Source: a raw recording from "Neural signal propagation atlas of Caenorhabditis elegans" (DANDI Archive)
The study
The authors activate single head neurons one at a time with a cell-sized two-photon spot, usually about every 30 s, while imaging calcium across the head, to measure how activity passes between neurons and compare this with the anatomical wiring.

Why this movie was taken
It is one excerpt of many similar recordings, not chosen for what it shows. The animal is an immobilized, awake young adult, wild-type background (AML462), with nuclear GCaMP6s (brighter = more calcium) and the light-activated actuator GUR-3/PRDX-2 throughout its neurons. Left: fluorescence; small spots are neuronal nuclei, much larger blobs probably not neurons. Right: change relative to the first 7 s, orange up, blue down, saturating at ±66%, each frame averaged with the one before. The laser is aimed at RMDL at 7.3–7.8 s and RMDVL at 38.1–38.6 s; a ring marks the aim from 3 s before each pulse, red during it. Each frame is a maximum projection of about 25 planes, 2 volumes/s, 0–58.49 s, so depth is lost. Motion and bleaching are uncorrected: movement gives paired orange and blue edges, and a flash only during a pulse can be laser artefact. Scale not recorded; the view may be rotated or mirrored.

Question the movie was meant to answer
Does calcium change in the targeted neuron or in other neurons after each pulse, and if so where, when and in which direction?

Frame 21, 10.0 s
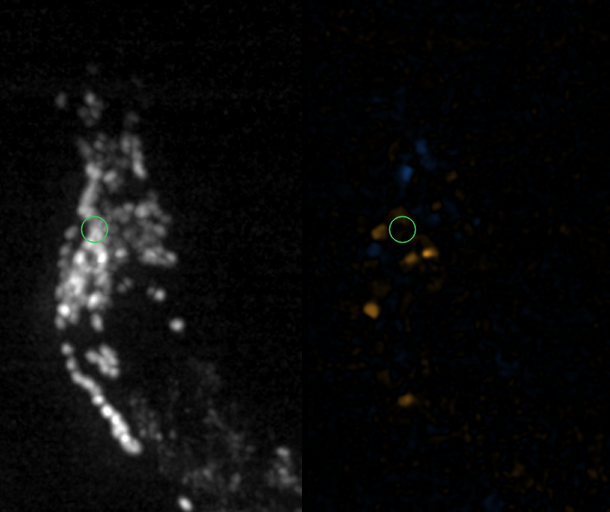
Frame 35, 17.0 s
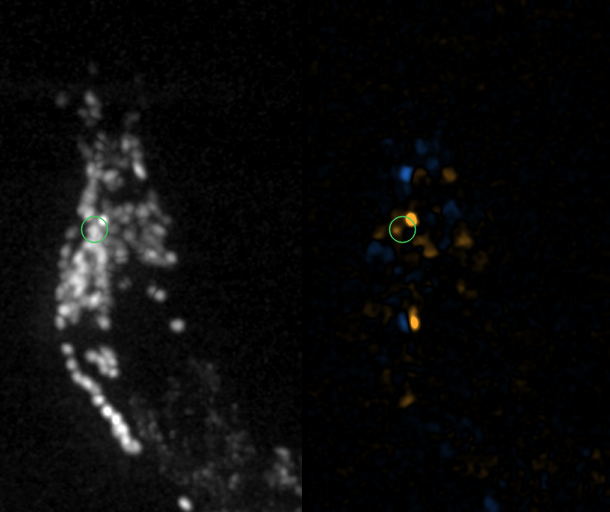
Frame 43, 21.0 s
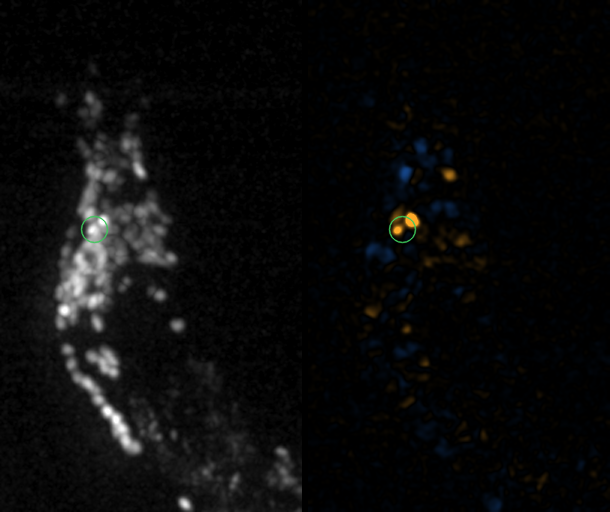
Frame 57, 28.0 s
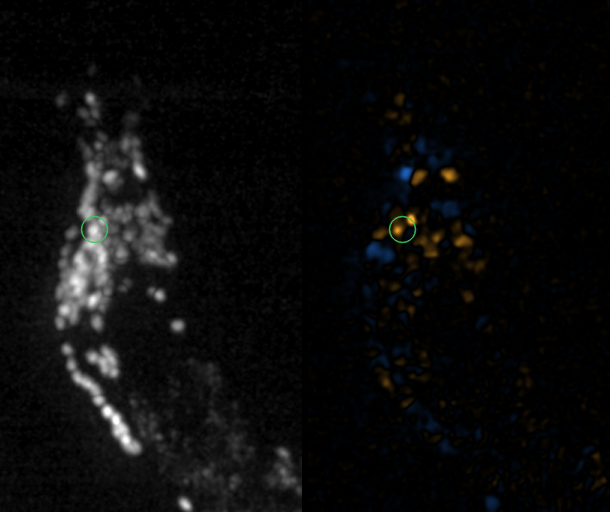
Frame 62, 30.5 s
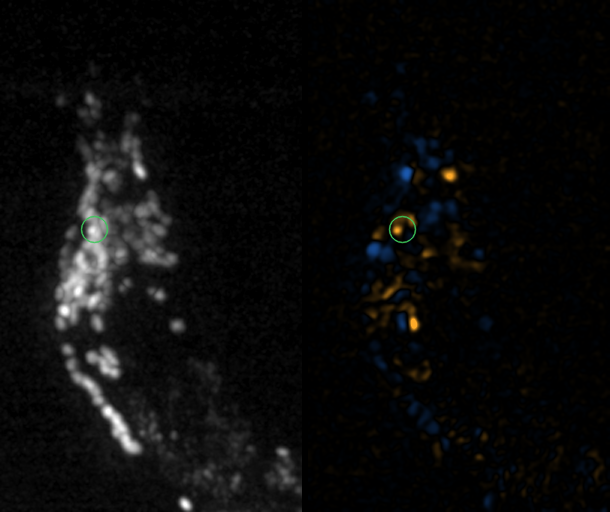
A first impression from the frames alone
A neighbour of the target, not the target itself, gives the largest and earliest strong calcium transient after the RMDL pulse. Seen: this nucleus is quiet before the pulse, starts at about 11.5-12 s (about 4 s after it), ramps to roughly three times resting brightness, plateaus until about 24.5 s and is a remnant by 30.5 s. No matching dark edge accompanies it, and the nucleus inside the ring rises later and less. Inference: the spot may have excited this cell slowly, the assigned target may be wrong in depth or identity, a delayed synaptic or peptide input may have reached it, or it changed state spontaneously. If off-target excitation occurs, responses attributed to RMDL could partly start from this cell.

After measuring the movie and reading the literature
Cell beside the laser's aim brightened most
After one laser pulse aimed at one worm neuron, a cell just beside the aim point brightened about threefold from 4 seconds later, before and more strongly than the cell nearest the aim, but a single trial seen without depth cannot tell whether the laser, another neuron or chance caused it.

The cause cannot be assigned from this movie: there is one RMDL pulse, depth is lost, and the spot's 3D position and cell identities are missing. The observation itself holds, for 1 cell in 1 trial. A nucleus 8 source pixels from the RMDL aim is quiet before the pulse, begins to brighten 3.8 s after pulse start, reaches three times resting brightness, and fades by about 37 s. It is the largest rise in the movie and the only one of 63 nuclei to pass a +1.0 quiet-baseline detector. The nucleus nearest the aim starts about 1.6 s later and reaches only +0.79.

Could the processing have made it? Drift is below 0.4 px, brightness is steady, and a 56-count rise has no dark partner deeper than 3.5 counts. The maximum projection cannot invent a 20 s rise in still tissue, but it merges depths: the cell could lie well above or below the aim, and the 'target' nucleus may not be the one I measured. Frame averaging affects the right panel only; I measured the left. The one-minute excerpt removes repeats and earlier history.

Direct excitation through displaced aim, labelling error or spot margin leads narrowly (0.40). The cell's shape matches four target responses from three other worms better than the aim nucleus does, and some pulse-time brightening appears on its side. Against this, it starts later than all 3 usable target fits and reaches half-maximum later than all 4; flash outside the ring was weak; and the RMDVL pulse, aimed about equally close in projection, did nothing to it. Depth or refractoriness could explain that, untested. Propagation (0.30) fits the delay but not the lag of the candidate target. Coincidence (0.25) is serious: 17 of 22 large rises found in six movies were far from any known aim, although none was in this movie.

Among 7 pulses in four other movies, 4 had their strongest local rise near the aim, 1 (RID, a dim cell) was displaced by about 9 pixels, and 2 showed none. So I claim no general pattern.

The nearest paper is the source (PMC10632145), which reports no activation 4 um off in depth and silence in most, not all, close neighbours. What is left as new is one measured example of a known ambiguity: the strongest early responder need not be the nucleus at the drawn aim. Per-plane traces with recorded spot positions over all RMDL pulses would settle it.

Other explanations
1. Propagation from the target or another directly hit cell: about 0.30. For: delay longer than target responses; the atlas includes multi-hop and extrasynaptic signals. Against: the only candidate target seen responding starts about 1.6 s later in nuclear calcium. Untested.
2. Spontaneous transient coinciding with the pulse: about 0.25 (raised after). For: 17 of 22 large quiet-baseline rises in 6 movies were over 15 source px from any known aim; none of these can be proven spontaneous, and 7 come from the movie lacking pulse times. Against: in this movie 0 of 63 nuclei had such a rise away from the aims, and of 1003 far windows none reached +1.5, 26 reached +0.79. Windows overlap and the cell was selected afterwards, so no P value is claimed.
3. Neighbour drives the nucleus nearest the aim: possible with any of these; their jitter correlates (0.80), but blur or shared depth sampling would do so.
4. Movement, focus, bleaching, ring or laser flash: about 0.05. Drift under 0.4 px, no dark partner, and the pulse-frame rise returns near baseline before the ramp.

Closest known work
PMC10632145 (opened), nearest: same experiment; tests neighbour activation as a population statement. New here: one measured trial in which a cell beside the aim leads and exceeds the nucleus nearest the aim; I did not find this in the passages read.
PMC11228852 (TWISP, opened in part): same actuator system and stimulation; AIYL pulse gives large AIYL, AIMR and AIML responses without known monosynaptic links. Differs: other cells, no claim on spot adjacency or order in the passages read.
PMC13014349 (opened in part): off-target stimulation of nearby neurons by two-photon holography in mouse CA1. Same general failure mode; different organism, actuator and optics.
PMC7704255, PMC6602206 (search abstracts only): plateau potentials in RMD; modelling of RMD. No stimulated-neighbour test.

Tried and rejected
Corrected on review: my first draft counted 6 other-movie pulses; there are 7. It also called the separation one nuclear diameter; it is about 1.3 blurred widths. Flash centroid is a weak location test because it is forced inside the ring mask. Jitter correlation is not a usable depth proxy. The AIYR onset fit is discarded because it was negative. The event detector found this cell, the AIYR cell and the unidentified target of worm 111, but missed the AVEL, SAADL and RID-movie responders, so its counts are minimum counts; some worm 93 events may include movement. Movement and bleaching rejected as the cause. Searches found no critique or reanalysis of off-target effects in the atlas.

